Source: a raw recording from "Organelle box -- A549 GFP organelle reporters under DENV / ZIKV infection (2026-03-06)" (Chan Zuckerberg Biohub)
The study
Live A549 human lung adenocarcinoma cells, each well carrying one GFP-tagged organelle marker, were imaged in 3D every 6 h on a spinning-disk confocal in two uninfected control wells, a Dengue well and a Zika well.

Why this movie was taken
It is one of 9 fields of the Dengue well (C5) with GFP-tagged ATP1B3, a plasma membrane marker; companion fields come from the same well, uninfected wells A5 and B5 and Zika well D5. The collection records organelle reporters over time with and without virus; this field was not chosen for what it shows. Left panel: GFP, maximum projection that may not span the cells' whole depth, gamma 0.7, fixed contrast; the brightest parts can saturate. Right: label-free phase, one plane, same field. Four frames at 0, 6, 12 and 18 h after the first; filming began a few hours after virus was added (exact delay and dose not given). 0.353 µm per pixel. No channel reports which cells are infected. Cells can move, divide or detach unseen between frames; bleaching, drift and focus are uncorrected. Fields of one well may overlap and are not independent replicates.

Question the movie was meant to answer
Do the distribution and brightness of the ATP1B3 reporter, and the cells' shape and number, change over 18 h in the Dengue well, and does any change differ from the uninfected wells?

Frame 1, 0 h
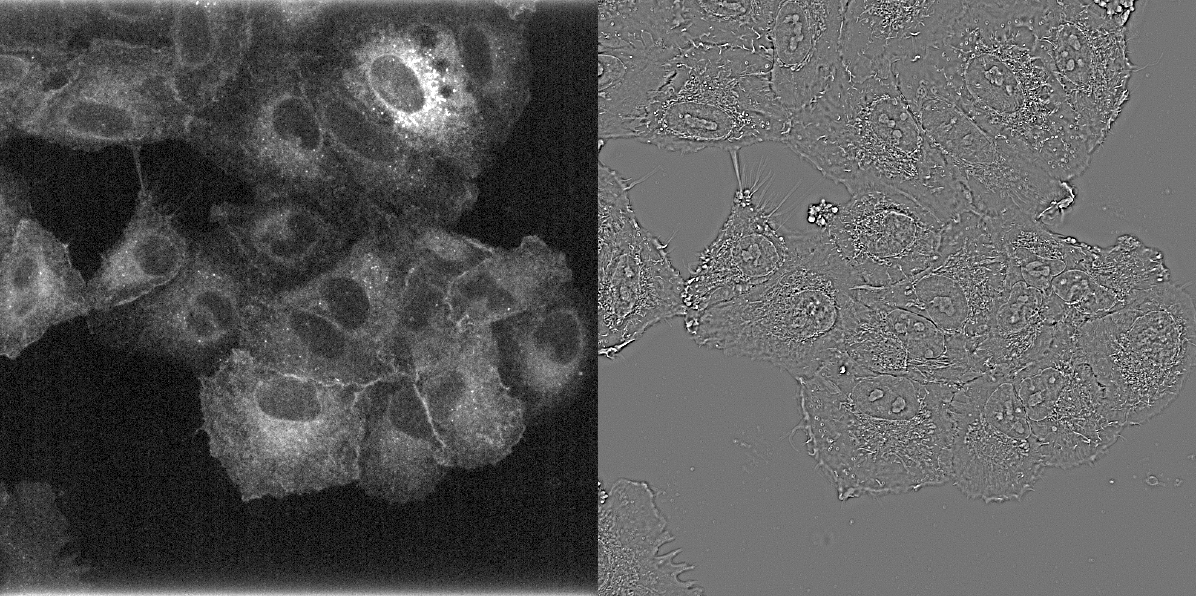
These A549 lung epithelial cells carry GFP on ATP1B3, the β3 subunit of the sodium-potassium pump. In other work, β subunits help the catalytic α subunit fold, leave the ER and reach the plasma membrane, where the pump exports three sodium ions and imports two potassium ions per ATP. Dengue enters by endocytosis and replicates on remodelled ER membranes, so infection could alter the reporter's synthesis, trafficking or surface retention, or the cells' adhesion and survival.

At this point the cells form healthy-looking, flat islands with intact nuclei, clear nucleoli and open ground to spread into. ATP1B3 lines some cell-cell contacts as bright seams, where two membranes stand edge-on, and hazes over cell bodies, probably from upper and lower membranes projected together. It is also concentrated around the dark nuclei, with scattered puncta, consistent with protein in the ER-Golgi pathway and in endosomes. One upper cell is far brighter, mostly internally, and holds round signal-free inclusions, possibly vacuoles or lipid droplets; higher expression explains this as well as stress or infection would. A triangular cell stays tethered to the upper island by a thin process. A small cluster of round bodies may be a dead cell's remains. Virus was added hours earlier, so this is not a pre-infection baseline, and no cell can be called infected.

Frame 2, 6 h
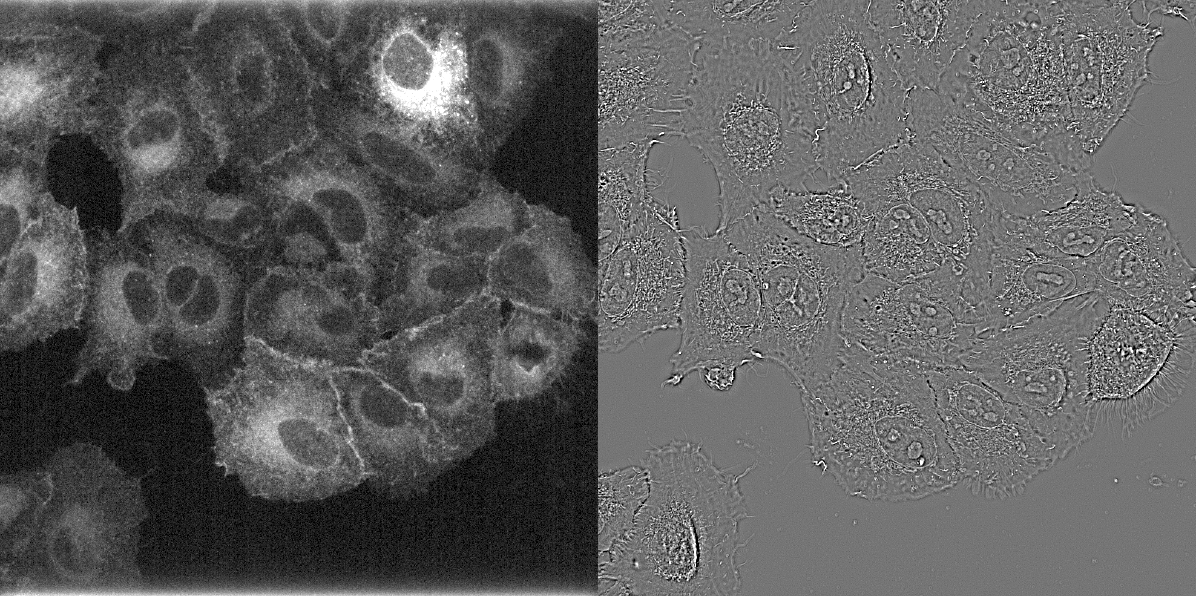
The islands are still spreading and knitting together, so adhesion and motility look intact. Migrating cells have split the gap beneath the upper island, roughly 2500 µm² before, into an oval gap of about 670 µm² and a smaller hole. The tether is gone; the triangular cell is probably the one now lying left of the paired nuclei, since it already bordered that cell, but six hours is a long gap. ATP1B3 now draws longer, more continuous seams between the lower cells, as expected if their contacts have lengthened or steepened and hold more pump-bearing membrane edge-on.

Several cells carry stronger ATP1B3 beside the nucleus, including one with a cap on one side, probably Golgi-ER cargo or a thicker cell centre. The very bright cell is brighter still, and its inclusions are no longer distinct. Virus-altered trafficking is possible, but so are rising expression and shape change.

The right-edge cell has contracted, leaving retraction fibres around a compact body. Its nuclear outline and nucleoli are gone, and an irregular ATP1B3-free zone holds dense bars, probably chromosomes in mitosis with membranes excluded from the spindle. Two closely apposed nuclear profiles share one perinuclear rim, with a bright ATP1B3 partition between them. The probable same cell already showed such a line at 0 h, so this is a binucleate cell or a deeply cleft nucleus rather than a fresh division.

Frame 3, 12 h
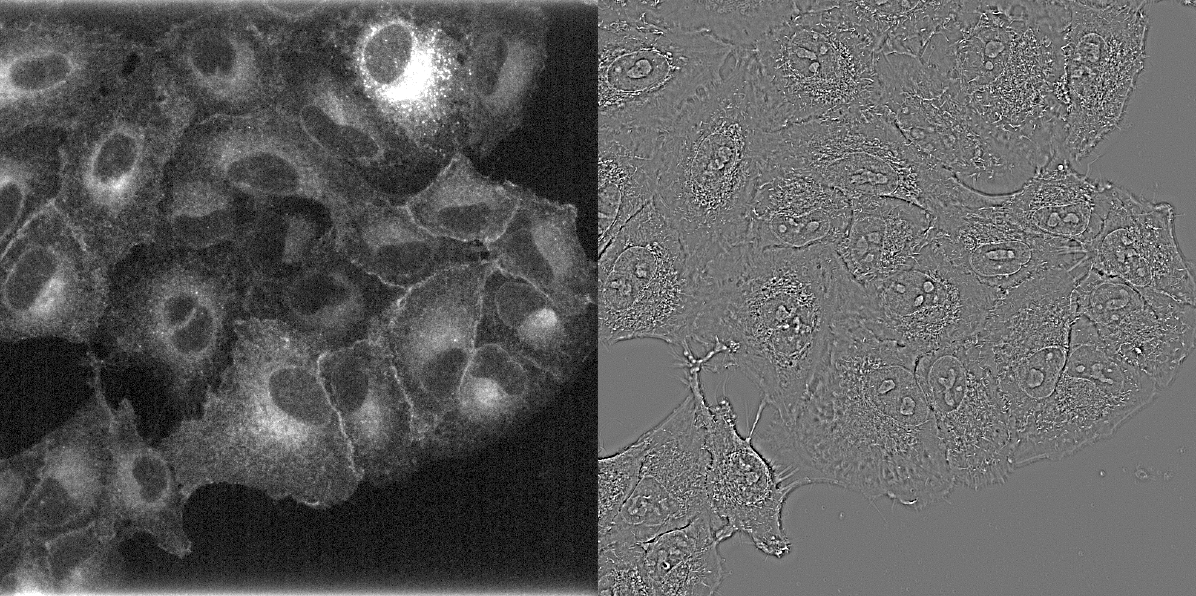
The epithelium is still proliferating and closing its gaps, with no general rounding or cell loss that would indicate a cytopathic effect. Where the contracted right-edge cell sat, two flat cells now lie side by side, which strengthens the mitosis reading, though the division itself fell between frames. Bright ATP1B3 seams mark their borders with older neighbours, while only a faint, broken line runs between them, as expected if their mutual contact is young or shallow. Each has a compact ATP1B3 patch beside its nucleus, probably Golgi-region cargo; in other mammalian cells the Golgi disassembles in mitosis and must be rebuilt afterwards (PMC5879097). Viral remodelling can't be excluded.

Cells have filled the upper-left gap and the small hole. The lower-left island has gained cells, by division or immigration, and now reaches the main sheet through a spreading cell and a thin process. Pump-bearing seams outline more of the right-hand cells, so surface delivery evidently continues.

The paired nuclear profiles remain together in one rim with the ATP1B3 partition still between them, so this is a stable state rather than a passing division stage. Their left-hand neighbour has left its place. It may have detached, or moved into the lower-left island, where a cell trails its thin process toward the vacated spot. The brightest cell stays attached, with scattered puncta, probably endosomes or secretory carriers.

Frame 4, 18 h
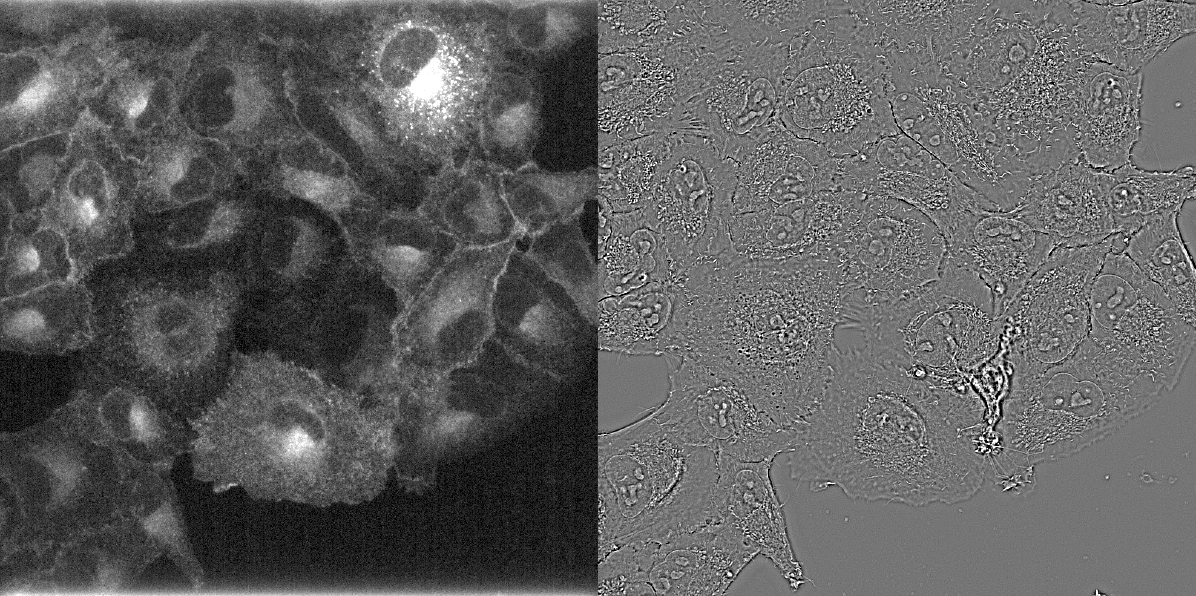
The sheet keeps growing and closing, but one cell within it has probably died. The neighbour of the large lower cell has gone, along with the ATP1B3 seam between them. A shrunken, branched, highly refractile body lies near its place, carrying little more ATP1B3 than its surroundings, probably the collapsed cell. Dengue could have killed it, but so could ordinary death or imaging stress; contracted refractile cells also appear in uninfected wells at this time.

Beside it, a cell with a clear round nucleus is now almost ATP1B3-dark. Its nuclear size and three nucleoli match a dim cell that had a juxtanuclear cap six hours earlier, so it has probably lost most of that cap, and a small pocket of bare ground has opened next to it. Lower synthesis, faster turnover or flattening out of the projected depth could each do this.

Compact ATP1B3 patches now sit beside many nuclei, particularly in the left-hand and central cells, probably Golgi-region cargo or thicker cell centres. Similar patches occur in uninfected fields, so virus is not needed to produce them. Seams still outline cells, consistent with continued surface delivery. The presumed daughters' patches have become weaker and more diffuse, consistent with post-mitotic recovery.

Two small cells sharing a seam replace one at the left, probably after division, and the lower-left island now joins the sheet broadly. The paired nuclear profiles persist, still divided by an ATP1B3 line.

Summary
ATP1B3 helps assemble the sodium-potassium pump in the ER and accompanies it through the Golgi to the plasma membrane (PMC8192048), so this reporter shows both cargo in transit and surface protein. At 0 h the A549 cells formed flat, spreading islands, with ATP1B3 around nuclei and along some contacts. By 6 h they had narrowed the gaps and formed longer seams, and one right-edge cell had contracted, apparently in mitosis. At 12 h two flat cells occupied its place, probably daughters of a division between frames, and the lower-left island touched the main sheet. By 18 h the islands had joined broadly, and many cells carried compact ATP1B3 patches beside the nucleus, probably Golgi-region cargo, while seams persisted elsewhere. One refractile, collapsed body appeared where the large lower cell's neighbour had been; it is probably a dead cell, though the link is unproven. A dim cell beside it became almost ATP1B3-dark. A cell with two apposed nuclear profiles kept them throughout. The brightest cell stayed attached, brightening between 0 and 6 h. Cells covered about 61% of the field at first and 78% at the end, with no widespread cytopathic effect.

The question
The movie answers this partly. ATP1B3 distribution changes: diffuse perinuclear signal at 0 h gives way to caps in some cells at 6 and 12 h and compact patches in many at 18 h. Total seam length rises by 6 h, roughly in proportion to the sheet, and one seam is lost at 18 h. Mean reporter brightness over cells stays level, although a few cells brighten or dim. Cells spread and their number appears to rise, although immigration contributes and one probable death occurs by 18 h. Three uninfected fields, from two wells, also fill in, keep level brightness to within about 10%, contain juxtanuclear patches and include contracted refractile cells at 18 h. Relative to each field's brightness, the density of compact bright spots here stays within the range of those controls. No Dengue-specific difference is therefore established, but with few fields, no marker of infected cells and no pre-infection frame, a subtle effect or one confined to infected cells can't be excluded.

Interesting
1. Juxtanuclear ATP1B3 becomes compact in many cells by 18 h. Crowding, recent division or higher synthesis could explain it, and uninfected cells show similar patches, though some control fields don't show the increase with time. I'm fairly sure of the pattern, unsure of the cause. Compare density-matched control and Zika cells, with Golgi, ER and viral NS3 staining.

2. One cell beside the collapsed body loses most of its juxtanuclear ATP1B3 between 12 and 18 h, if nuclear size and nucleoli identify it correctly. It was already dim. In another study, DENV-2-infected A549 cells at 28 h yielded ATP1B3 at about half the mock level in a proteomic extract (PMC3966871), so infection is a candidate, as are flattening and turnover; confidence in any infection link is low. Full z-stacks, GFP transcript and viral RNA measurements would separate these.

3. The large lower cell spreads by about a quarter between 6 and 12 h, to roughly 2700 µm², while its neighbour's seam is still intact. After that neighbour disappears, its area holds steady and it shifts into the vacated side, with grainy ATP1B3 across its body. Loss of contact may thus redirect spreading rather than permit it. Confidence is moderate for the shape change, low for causation. Laser-ablate a neighbour in uninfected cells and track ATP1B3 by fast imaging and photobleaching.

